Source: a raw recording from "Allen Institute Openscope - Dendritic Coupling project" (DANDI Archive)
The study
Awake, head-fixed mice, free to run on a wheel, watched Gabor sequences and natural movies. They were habituated to these patterns, which were violated in later sessions. A dual-beam two-photon mesoscope recorded two depths at once, to ask whether coupling between apical dendrites and somata depends on how well visual input matches predictions.

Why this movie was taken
It is one recording of many, not chosen for its content, from a session with reversed playback. Female mouse 647715 (Rbp4-Cre;Camk2a-tTA;Ai93, 156 days), primary visual cortex; GCaMP6f in layer 5 pyramidal neurons, brighter when calcium rises. Left: nominal depth 8 µm, aimed at apical dendrites; right: 324 µm, aimed at cell bodies. Bright cells can ghost between panels. Clip 0 to 50.11 s, 160 frames, about 0.31 s apart (9.5 Hz, 3 averaged). Movies: 'flower' reversed then forward 0.7-9.7 s; 'Touch of Evil' forward 10.7-19.7; 'flower' forward then reversed 20.7-29.7; 'flower' reversed 30.7-39.7; 'Touch of Evil' reversed then forward 40.7-49.7; blank between. The mouse ran throughout (2.5 s means 13-46 cm/s). Authors motion-corrected and denoised; fixed contrast set separately per panel, gamma 0.7; scale unknown.

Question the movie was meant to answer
How does calcium activity in each plane vary over time, and does it relate between planes or to forward, reversed and switching movies?

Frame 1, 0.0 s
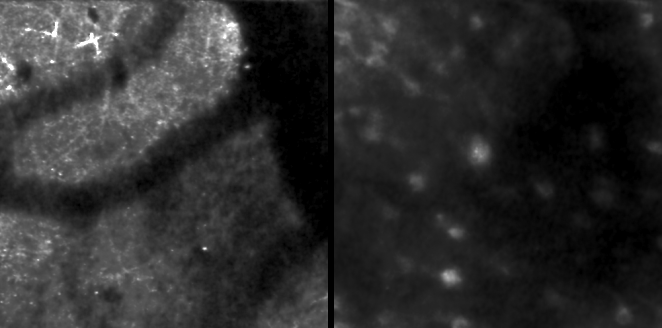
Layer 5 pyramidal neurons span the depth of visual cortex. Their somata sit deep, and apical dendrites climb to tufts near the pia. In other work, somata and basal dendrites receive much of the feedforward visual drive, while tufts collect long-range feedback that may carry predictions. Sodium spikes can back-propagate into the tuft, and dendritic calcium spikes can promote somatic bursts, so the two compartments can be coupled or act apart. Filming both while familiar movies play forward, reversed or switching asks whether this coupling depends on expectation.

The animal is running before a blank screen, 0.7 s before the first movie, so any calcium now reflects ongoing activity and running state rather than movie drive. In the superficial plane, fine processes and puncta fill the neuropil, and a few branched dendrites are already much brighter than their neighbours. Broad unlabelled bands are probably pial vessels. The deep plane is dimmer beneath the large dark area, as expected if a vessel blocks light. Several scattered cell bodies there stand out, but one frame cannot separate calcium from high GCaMP6f expression. Diffuse patches below the brightest dendrites may be ghosts, and matching positions do not show that a tuft and soma belong to one cell.

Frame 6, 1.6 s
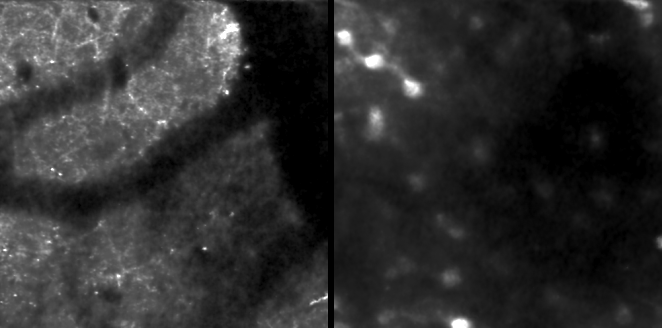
Several layer 5 neurons became active shortly after the reversed flower movie began at 0.7 s. A cluster of deep somata brightened steeply between 0.9 and 1.6 s. The outermost of three neighbours in a row led and the middle one lagged, so each probably fired its own burst. The faint processes between them are probably dendrites. A soma at the field's lower edge rose with the outermost, and a group in the far upper corner followed. This delay fits visual onset plus GCaMP6f's rise, but one trial cannot exclude running or spontaneous activity.

The activity is selective: the large central soma was already losing calcium in the first frames and faded by 0.9 s, showing that its earlier brightness was a decaying transient. In the superficial plane, the bright dendrites had dimmed mostly by 0.3 s, so both were finishing events that began before the clip. Thin dendrites clear calcium faster than somata, so the two may share an origin. Different dendrites and scattered puncta brightened by 1.3-1.6 s. Both planes therefore gained activity together. The deep patches suspected as ghosts outlasted the dendrites, and some became active somata, so most are probably real cells.

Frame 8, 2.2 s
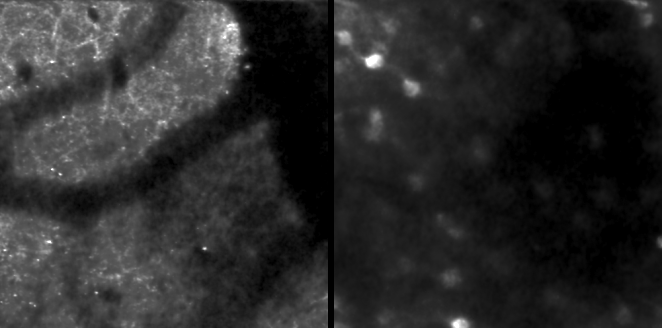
Most of the layer 5 cells that fired after movie onset are now clearing their calcium, although the reversed flower movie is still playing. The outermost soma of the row, first to rise, has dimmed most. The innermost follows, and the processes between them fade too. The middle soma, which lagged on the way up, stays brightest, which supports separate firing in each cell and suggests a later or longer burst, though display saturation could hide its early decay. A fall over about 0.6 s fits GCaMP6f clearance once spiking slows. The cells may prefer particular scenes or adapt after onset, but running could also contribute.

Tuft activity is subsiding too. The short bright dendrite at the edge of the superficial field is nearly gone by 2.2 s, and the branches near the large vessel that lit with the somata have dimmed. Only a small punctum brightens, with no new branch joining in. The planes thus decline broadly together, which shows shared timing but not coupling within a cell.

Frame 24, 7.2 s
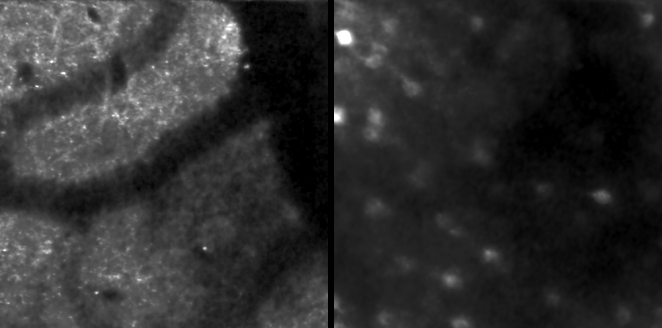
Layer 5 has handed activity from one group of cells to another. The middle soma of the row and the cell at the lower edge cleared most of their calcium by about 4 s and stayed low; the innermost did so after a second, smaller rise near 3.2 s. The innermost then shows a dim centre, as expected when GCaMP is kept out of the nucleus. The outermost soma fired again, climbing from 5.7 s, jumping by 6.3 s and staying bright at 7.2 s, so its earlier fall was not lasting silence. A soma near the vessel shadow rose from 6.3 s, a cell at the near edge from 6.9 s, and one of a vertical pair followed by 7.2 s.

If the reversed-to-forward switch falls midway, near 5.2 s, this recruitment follows it. However, another soma was already rising by 5.0 s, and scene content or running could also drive these cells.

In the superficial plane, puncta brightened beside the large vessel by 7.2 s, with no branch-wide event. Both planes changed their active members, but this does not demonstrate coupling within a cell.

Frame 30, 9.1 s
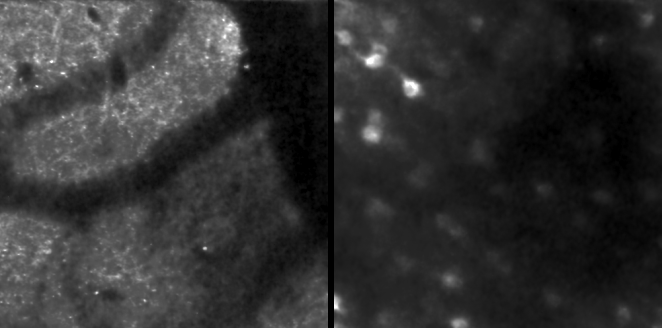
Layer 5 activity keeps passing between neighbouring cells rather than rising across the population. The row's outermost soma clears its calcium while the innermost rises steeply from 8.2 s, and the middle soma jumps only by 9.1 s. The process beside the innermost lights with it while the middle soma is still dim, so it is probably that cell's proximal dendrite. In the vertical pair, the upper soma peaks by 7.6 s and decays before the lower one rises at 9.1 s, again indicating separate firing. The cell near the vessel shadow falls silent.

The large central soma flares briefly at 7.9 s, more weakly than in the first frame, and the dendrites that were bright with it then stay dark. If they belong to it, this event did not spread into the tuft; if not, the earlier match was chance.

If playback reversed direction near 5.2 s, scenes from about 1-2 s are now returning, when the innermost and middle cells last fired. That suggests scene tuning, although the outermost cell's earlier burst does not mirror, and running remains an alternative.

Tuft puncta beside the large vessel fade while these somata brighten, with no matching tuft surge visible. The active somata's tufts may lie outside this plane, so this does not show uncoupling.

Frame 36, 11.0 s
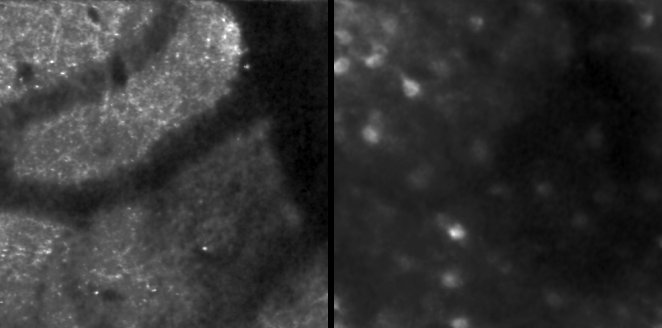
Layer 5 cells that were active late in the flower movie keep clearing their calcium through the blank, while a different neuron fires without any movie on screen. The innermost soma of the row peaked near 8.5-8.8 s and was already falling before the movie ended at 9.7 s, as was the lower cell of the vertical pair, so their bursts ended by themselves. The middle one holds until 9.8 s, then falls to 10.7 s. Only its decay matches the loss of visual drive, and it too may simply have finished its burst.

One soma of a diagonal pair begins to rise by 10.1 s, climbs steeply and peaks near 10.7 s, while its neighbour stays dim. This could be an offset response, or running-related or spontaneous firing.

By 11.0 s, 0.3 s into "Touch of Evil", an edge soma beside the row jumps, showing a dim nucleus. It had stayed dark through the whole flower movie. The innermost and lower-pair cells tick up slightly. This may be an onset response, but needs later frames. Tuft activity stays nearly steady, with no matching surge during the somatic burst in the blank.

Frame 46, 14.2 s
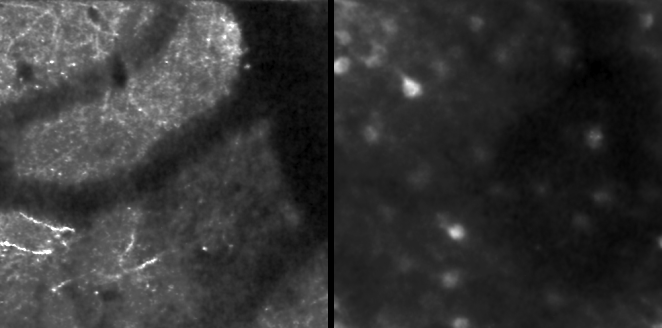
Layer 5 tuft branches have just fired together, the strongest superficial event so far. Between 13.6 and 14.2 s, several long dendritic segments brighten along much of their visible length, beyond isolated puncta. Such branch-wide calcium entry fits a dendritic calcium spike or back-propagating burst, in one tuft or several overlapping ones. A smaller dendritic flare at the opposite edge, at 12.6-12.9 s, had cleared by 13.2 s.

The earlier somatic rise was probably a response to the start of this movie: the edge, innermost and lower-pair somata peak at 11.3-11.7 s, 0.6-1 s into "Touch of Evil", then decline. The edge soma was silent at the flower onset, so it responds to this movie rather than to any onset. Activity then passes to a soma above the lower edge at 12.6 s and one in the vessel shadow at 12.9 s, and the edge soma fires again by 13.2-13.6 s.

The innermost soma jumps at 13.9 s, as the branches begin to brighten, and another shadowed soma brightens with it. The timing allows coupling but does not show that they are one cell. Playback is steadily forward, so a switch cannot explain it; scene content or running might.

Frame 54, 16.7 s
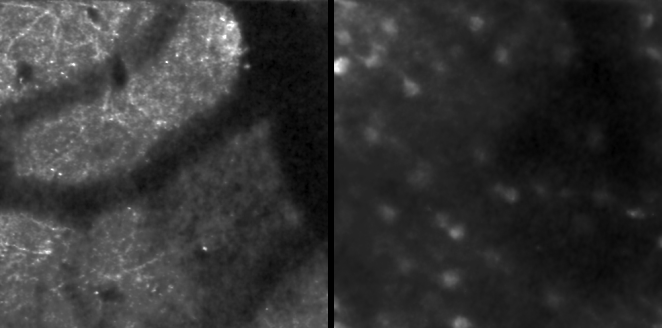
Layer 5 tuft activity passes from one set of branches to another, then subsides, while individual somata keep firing. The long branches that lit by 14.2 s stay bright at 14.5 s and clear most of their calcium by 15.1 s, as expected of a brief burst in thin processes. A curved dendrite across the large vessel rises at 14.5 s and fades by 15.4 s, and a short segment near it is bright only around 15.1 s. This staggering suggests separate dendritic events, in different tufts or in branches of one.

The innermost soma of the row declines alongside the first tuft event, but keeps a residual signal. An upper soma flares at 15.1 s, while the curved dendrite is still bright, and a second soma in the vessel shadow rises as the first fades. These overlaps permit coupling without showing it. By 16.7 s the edge soma is firing again and a central one is beginning to rise, with no matching tuft surge. Forward playback continues, so scene content, running or spontaneous activity could drive the handover.

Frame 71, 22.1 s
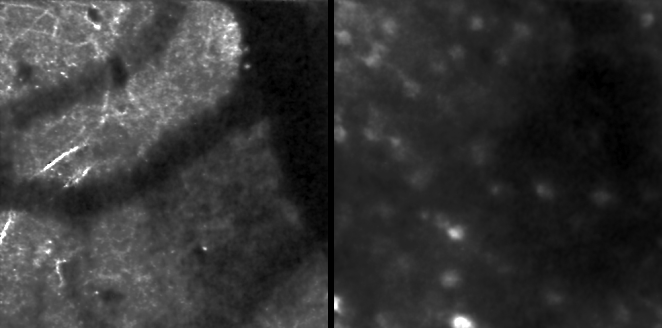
Layer 5 goes quiet around the end of "Touch of Evil", then tufts and somata light together soon after the forward flower movie begins at 20.7 s. Before this, the edge soma clears its calcium by 17.6 s as a soma near the upper edge bursts, then decays gradually until about 20 s. Most deep cells are dim at 21.1 s, but a soma at the near edge is already rising and peaks at 21.4 s, the first to respond.

From 21.7 s, four dendritic segments on both sides of the large vessel brighten, and by 22.1 s they are bright along much of their length, while nearby puncta barely change, so a focal shift is unlikely. The longest had glowed faintly since 19.5 s, perhaps from weak local input before a dendritic or back-propagating spike. A second near-edge soma, the lower-edge soma and the previously active cell of the diagonal pair rise over the same 0.6 s.

This third rise within about 1.5 s of a movie's start supports onset responses, although the cells recruited differ and the edge soma beside the row stays dark. Running remains possible. The planes are coactive, but the frames do not show which compartment led or whether any branch belongs to these cells.

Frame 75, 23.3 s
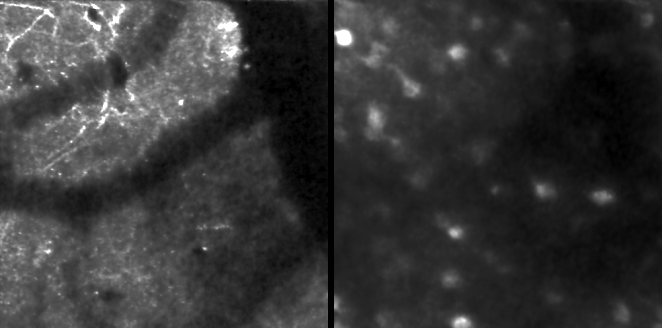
Layer 5 shifts from a few separately timed bursts to near-simultaneous activity in both planes. The earlier tuft segments have mostly cleared their calcium by 23.0 s. The row's outermost soma rises at 22.7 s and jumps at 23.0 s, while a cell beside the vertical pair peaks near 22.7 s and fades.

Then, within one 0.31 s step, at least five other somata brighten, including two by the vessel shadow, two near the upper edge and the upper cell of the vertical pair. The row's innermost soma begins to light together with its attached proximal dendrite. In the same step, branched tuft dendrites on both sides of a vessel light along their length, which fits dendritic calcium spikes or back-propagating bursts in one or more tufts. Some of these branches also lit at 14.5-14.8 s, and one of the two upper somata brightened with them then as now, so they may share a cell or an input.

The branches and somata do not match in shape or position, so ghosting alone is unlikely. Shared input, scene content or running could synchronise them without same-cell coupling. If the switch falls midway, near 25.2 s, this event precedes it.

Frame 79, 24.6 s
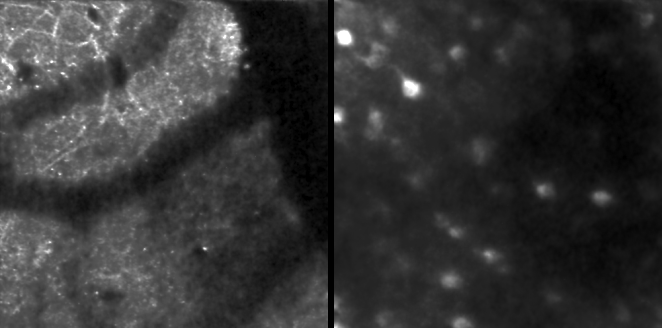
The synchronous layer 5 event breaks up, with tufts clearing their calcium while somata follow separate time courses. The branched dendrites beside the large vessel stay bright to 23.6 s, then fade markedly by 24.3 s, as expected after a brief dendritic or back-propagating spike. The row's innermost soma instead climbs steeply until about 24.0 s and stays bright, suggesting further spiking, and the outermost does the same. However, thin dendrites usually clear calcium faster than somata, so this difference does not show uncoupling.

Two upper somata peak near 23.6 s and fade, while the two cells in the vessel shadow dim more slowly. Other cells take over: a soma below the diagonal pair rises from 24.0 s as the pair's active cell declines, and the near-edge soma that fired at 7.2 s starts at 24.3 s and jumps at 24.6 s.

At 24.6 s the large central soma begins to rise, and the branched dendrites that were bright with it in the first frame begin to brighten in the same step. This pairing has now started twice. A midway switch would still lie ahead, so changing scene content, running or ongoing network activity are likelier drivers.

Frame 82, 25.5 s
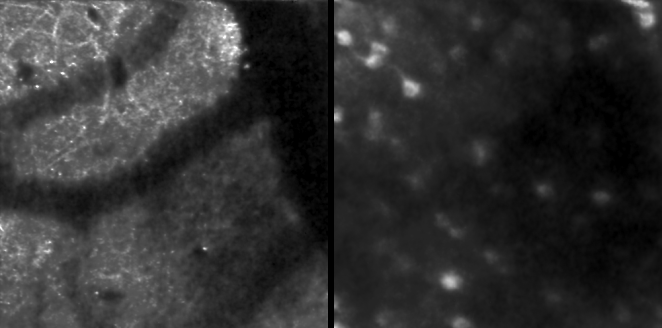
Layer 5 repeats a joint tuft and soma event. At 24.9 s, the same dendritic segments that were bright in the first frame light again along their length, then clear most of their calcium by 25.2-25.5 s, as expected of a short dendritic or back-propagating spike. The large central soma peaks at the same moment and fades by 25.5 s. The two rise together, and both were also bright at 0 s, so this soma is the best candidate so far for the owner of these branches. Its weaker flare at 7.9 s left the branches dark. That fits other work in which nearly all tuft events appear in the soma but smaller somatic events fade on their way to the tuft (PMC6974354). Shared input to two cells is not excluded.

Meanwhile the cells in the vessel shadow and the row's innermost soma keep clearing calcium. A group in the far upper corner jumps at 25.2 s and strengthens, and a lower soma climbs alongside it. The row's middle soma and the structure abutting it brighten together by 25.5 s.

If playback reverses near 25.2 s, the central soma and tuft event precede it and the corner jump is probably too early to be a response. Only the last rise is plausibly late enough, but scene content or running could equally explain it.

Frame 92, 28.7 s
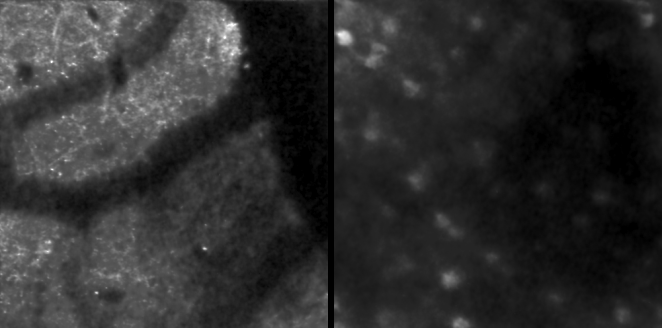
Layer 5 somata fire again around and after the expected switch, then pass activity among themselves. By 26.2 s the row's innermost soma brightens steeply before its last burst has fully cleared, and the lower-edge soma has jumped by 26.5 s. The structure abutting the middle soma peaks at 25.8 s and fades at once, while the middle soma stays bright beyond 26.5 s, which favours two separate cells over one soma around its nucleus. All then clear calcium over about a second, as the far-corner group fades.

The previously silent cell of the diagonal pair follows at 27.1 s. A soma above it peaks near 27.4 s, with the lower cell of the vertical pair also rising, and the row's outermost cell fires by 28.7 s.

The first of these rises come 0.3-1 s after a switch near 25.2 s, so surprise could contribute, but returning scenes or running could too. The row's order through this movie, outermost first and middle last, with a near-edge cell in between, was also seen in the later part of the first flower movie, so the movie itself may set it. No tuft event of similar strength is visible in this field, so strong somatic activity occurs here without a branch-wide surge; these cells' own tufts may lie elsewhere.

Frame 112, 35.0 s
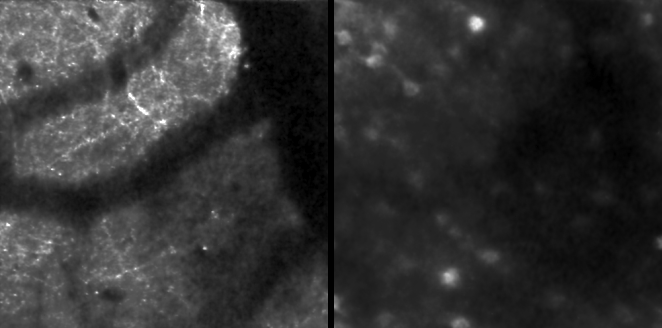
Layer 5 partly repeats its earlier response to the reversed flower movie, then produces another branch-wide tuft event. A soma in the vessel shadow is active at 29.6 s with the row's outermost cell, as the previous movie ends, and a cell of the diagonal pair at 30.9 s, only 0.2 s after the movie starts and so probably too early to be visually driven. The outermost and lower-edge somata jump together at 31.2 s and peak strongly at 31.5 s; the middle cell is strongly active by 32.8 s. The same cells fired after the first reversed onset, the middle one again lagging, though longer this time, which favours onset or scene responses. The innermost cell responds only weakly and late, and the vertical pair and far-corner group stay silent, so the repeat is incomplete.

A compact superficial cluster flares only around 31.8 s. By 35.0 s, long dendrites on both sides of the large vessel light together, as does an upper soma, with lower somata also stronger. Dendritic or back-propagating spikes could explain this, but same-cell coupling remains unproven. Playback is steadily reversed, so no switch triggered it; running or scene content might have.

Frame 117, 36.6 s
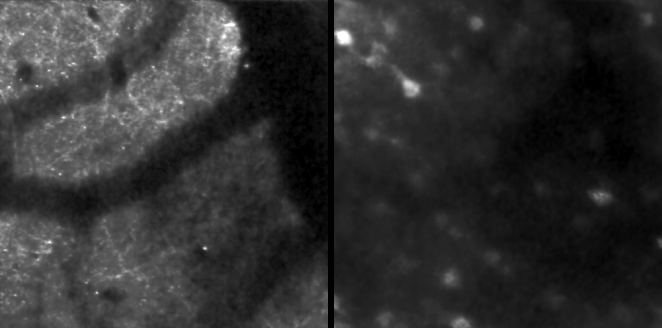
Layer 5 tufts finish a second brief volley before a different set of somata fires. The curved dendrite beside the large vessel stays bright to 35.3 s and clears much of its calcium by 35.6 s. In that step, other branches light along their length at the field's edge and across the vessel, then mostly fade by 36.2 s. This staggering suggests separate dendritic or back-propagating spikes. A small deep structure brightens with the second volley, but one coincidence cannot link them.

The upper soma active earlier decays while a cell in the vessel shadow starts rising at 36.2 s. By 36.6 s the row's outermost and innermost somata jump together, the innermost with its attached process, while the middle one stays dim. Shared input probably recruits these two selectively, with no matching tuft surge visible.

The outermost and a vessel-shadow soma fired at a similar delay in the first flower movie. Playback here is steadily reversed, so the earlier recruitment need not have been switch-driven; running could also contribute.

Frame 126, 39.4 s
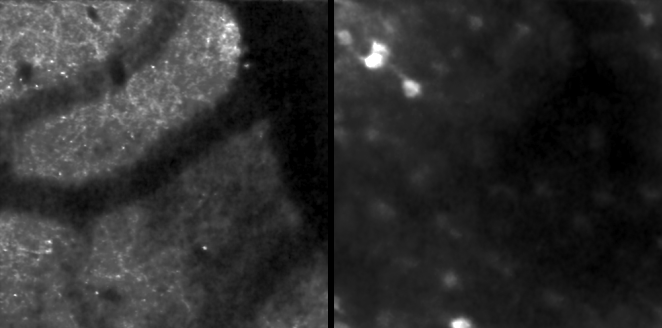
Layer 5 somata hand activity along the row again, with individual cells firing in turn and no matching tuft surge. The outermost and innermost cells stay strongly active to 37.2 s, when the near-edge soma below the row jumps, and all three then clear calcium. This is the cell that fired at 7.2 and 24.6 s in the earlier flower movies, not the edge soma beside the row, which stays dark. The vessel-shadow soma fades too, and a fainter neighbour is active only briefly.

By 38.1-38.4 s the middle soma flares steeply and the lower-edge soma strengthens. At 39.4 s the structure abutting the middle soma lights about 1 s after it, which again favours two cells, and the innermost soma fires again before fully clearing. Local or shared input probably recruits these neighbours at staggered times.

In all three flower presentations the later bursts run outermost, near-edge, then middle (6.3, 7.2, 9.1 s; 23.0, 24.6, 25.8 s; now 36.6, 37.2, 38.1 s), with the innermost before the middle each time. Because this playback is steadily reversed, their late firing needs neither a switch nor mirrored scenes, which weakens my earlier returning-scene idea. Running remains an alternative. Superficial branches mostly hold steady or fade, so somatic bursting occurs without a visible branch-wide event, although these cells' tufts may lie elsewhere.

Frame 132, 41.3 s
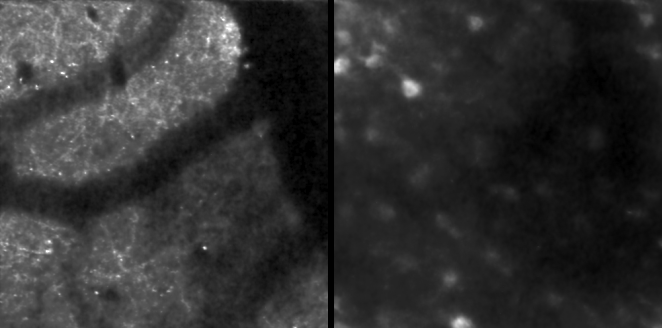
Layer 5 cells clear their calcium through the blank, then some of the same neurons fire again soon after "Touch of Evil" restarts. The middle soma of the row stays bright to 40.0 s, just after the flower movie ends, then decays over about a second. The structure abutting it lit later but is largely dim by 40.0-40.3 s, further support for separate cells. Clearance is not general silence: a lower soma brightens faintly at 40.0-40.3 s with no movie on screen.

The edge soma reappears at 41.0 s, about 0.3 s after the reversed movie starts, and is bright by 41.3 s, when the innermost soma also jumps. Both rose at similar delays at this movie's forward start. Yet the edge soma stayed dark through all three flower presentations and their starts, so it is not a general onset detector. It prefers something in "Touch of Evil" that is present soon after the start in both directions, although running could contribute.

Some superficial branches brighten modestly at 41.3 s. No strong branch-wide surge accompanies the somatic bursts, but their tufts may lie elsewhere.

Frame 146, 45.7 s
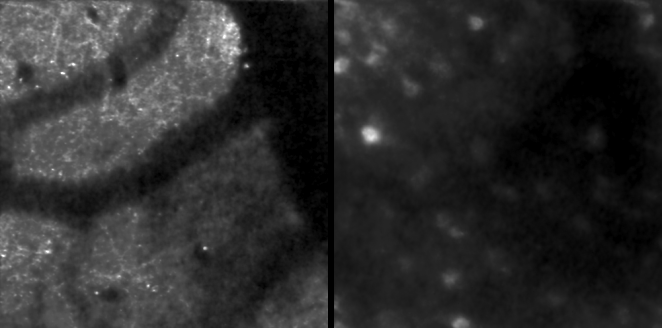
Layer 5 moves from a response near movie onset to a brief tuft event, then to separate somatic bursts. The innermost soma of the row clears most of its calcium by 42.9 s, while an upper soma jumps by 41.9 s and decays slowly with a second rise near 43.8 s. At 42.5 s, long dendritic segments brighten along their length, then largely clear by 43.2 s, as expected of dendritic or back-propagating spikes. They are mostly the branches that fired at 14.2-14.5 s in forward playback of this movie, so the set tends to fire as a unit, about 1.8 s into the movie now and 3.5 s then. The upper soma was already active, and a structure in the far upper deep corner lights with the tufts but fades more slowly. It was silent in the forward event, so it is unlikely to be their regular partner.

The edge soma fires again by 44.1 s, roughly 3 s after its onset burst, similar to its forward-playback timing. The lower cell of the vertical pair jumps by 44.8 s and strengthens to 46 s as the edge soma fades, with no tuft surge. If the switch falls near 45.2 s, both bursts began before it. Scene content, local input or running is likelier than surprise.

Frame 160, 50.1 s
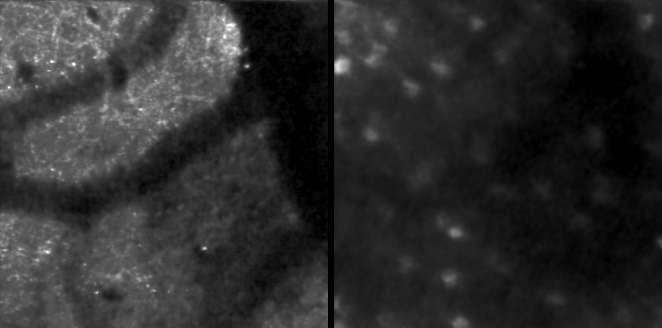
Layer 5 somata hand activity between scattered cells, and one fires again as the screen goes blank. The soma bursting at 45.7 s clears most of its calcium by 47.3 s, as an upper soma and one in the vessel shadow brighten. The row's innermost soma, next to that upper cell, joins by 47.9 s but fades first, which indicates separate firing. The previously active cell of the diagonal pair rises from 47.9 s, two more shadowed somata flare faintly around 48.5 s, and another upper soma peaks at 48.8 s. The broad recruitment, starting 1.5-2 s after a switch near 45.2 s, could reflect direction, scenes or running.

A short superficial branch brightens modestly around 48.5-49.2 s, but no branch-wide surge matches the somatic bursts; their own tufts may lie elsewhere.

The edge soma rises from 49.8 s, barely after the movie ends at 49.7 s, and is bright at 50.1 s while most others decay. It stayed dark at the four earlier movie ends and at every flower start, so a general response to screen transitions is unlikely; the last scenes of "Touch of Evil", running or spontaneous firing fit better. Across the clip, the central soma and one set of branches rose and fell together, but other tuft events have no clear partner and a consistent switch response remains unproven.

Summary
Layer 5 pyramidal neurons combine input arriving near their somata with input to apical tufts near the pia. Spikes can link the two compartments, and GCaMP6f reports the resulting calcium. Here the somata fired sparsely and in turn, most rising within a few frames and clearing over about a second or longer, so few cells were bright at once.

Many somata chose one movie. The row's outermost and middle somata and a near-edge soma fired in all three flower presentations and stayed nearly silent in "Touch of Evil"; the edge soma beside the row did the opposite. Rises clustered modestly after movie starts, and some somata also fired in blanks, for example at 10.1-10.7 s.

The tufts mostly showed steady puncta, punctuated by brief branch-wide events at 13.9-15.1, 22.1, 23.3-23.6, 24.9, 35.0-35.6 and 42.5 s. These fit dendritic calcium spikes or back-propagating bursts, and some branch sets recurred: 24.9 s repeated the set bright at 0 s, and 42.5 s that of 14.2 s. The 23.3 s event coincided with the widest somatic recruitment, whereas strong somatic bursts at 26.2-28.7 and 36.6-38.4 s had no matching tuft surge.

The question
The movie answers this partly. Activity in both planes varies clearly. The planes are sometimes coactive (22.1, 23.3, 24.9 and 35.0 s) and sometimes not (11.0 and 36.6 s). One link is specific: the large central soma and one branch set were bright together at 0 and 24.9 s, while a weaker somatic flare at 7.9 s left the branches dark. No dendrite was traced, so same-cell coupling is likely here but unproven, and the other tuft events have no clear partner.

Which movie played mattered more than its direction. No consistent response to reversal or switching appears: recruitment after the presumed midpoints near 5.2, 25.2 and 45.2 s was no greater overall than at other times, with different cells each time, and most tuft events came before a switch or during steady playback. Mean calcium in 2.5 s bins did not clearly follow running speed, but each condition ran once and the mouse ran throughout, so running and scene content are not separated.

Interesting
1. The central soma and its candidate branches brightened together again in the same field a day earlier, at 0 and 8.2 s of that recording, while weaker somatic events at 45-48 s spared the branches. This fits asymmetric coupling, in which small somatic events fade before the tuft (PMC6974354). Confidence is moderate to high for the pairing, moderate for one cell. Tracing the apical dendrite in a depth stack would settle it.

2. Later in each flower presentation the somata fired in the order outermost, near-edge, middle (6.3, 7.2, 9.1 s; 23.0, 24.6, 25.8 s; 36.6, 37.2, 38.1 s). A day earlier the order held in forward and reversed flower playback, and the edge soma again fired only in "Touch of Evil". Pure scene tuning would reverse the order with playback, so local sequence or slow dynamics may contribute. Confidence is moderate to high for the order and preference, low for the cause. Many repeats with shuffled scenes would test it.

3. The branch set that fired at 14.2-14.5 and 42.5 s also fired a day earlier, 2 s into reversed "Touch of Evil", close to the 1.8 s delay here. Another reversed start that day left it quiet. The tuft may be tuned to part of this movie, with variable gain. Confidence is moderate for recurrence, low for tuning. Repeats with pupil and running records, and silencing of feedback axons, would help.

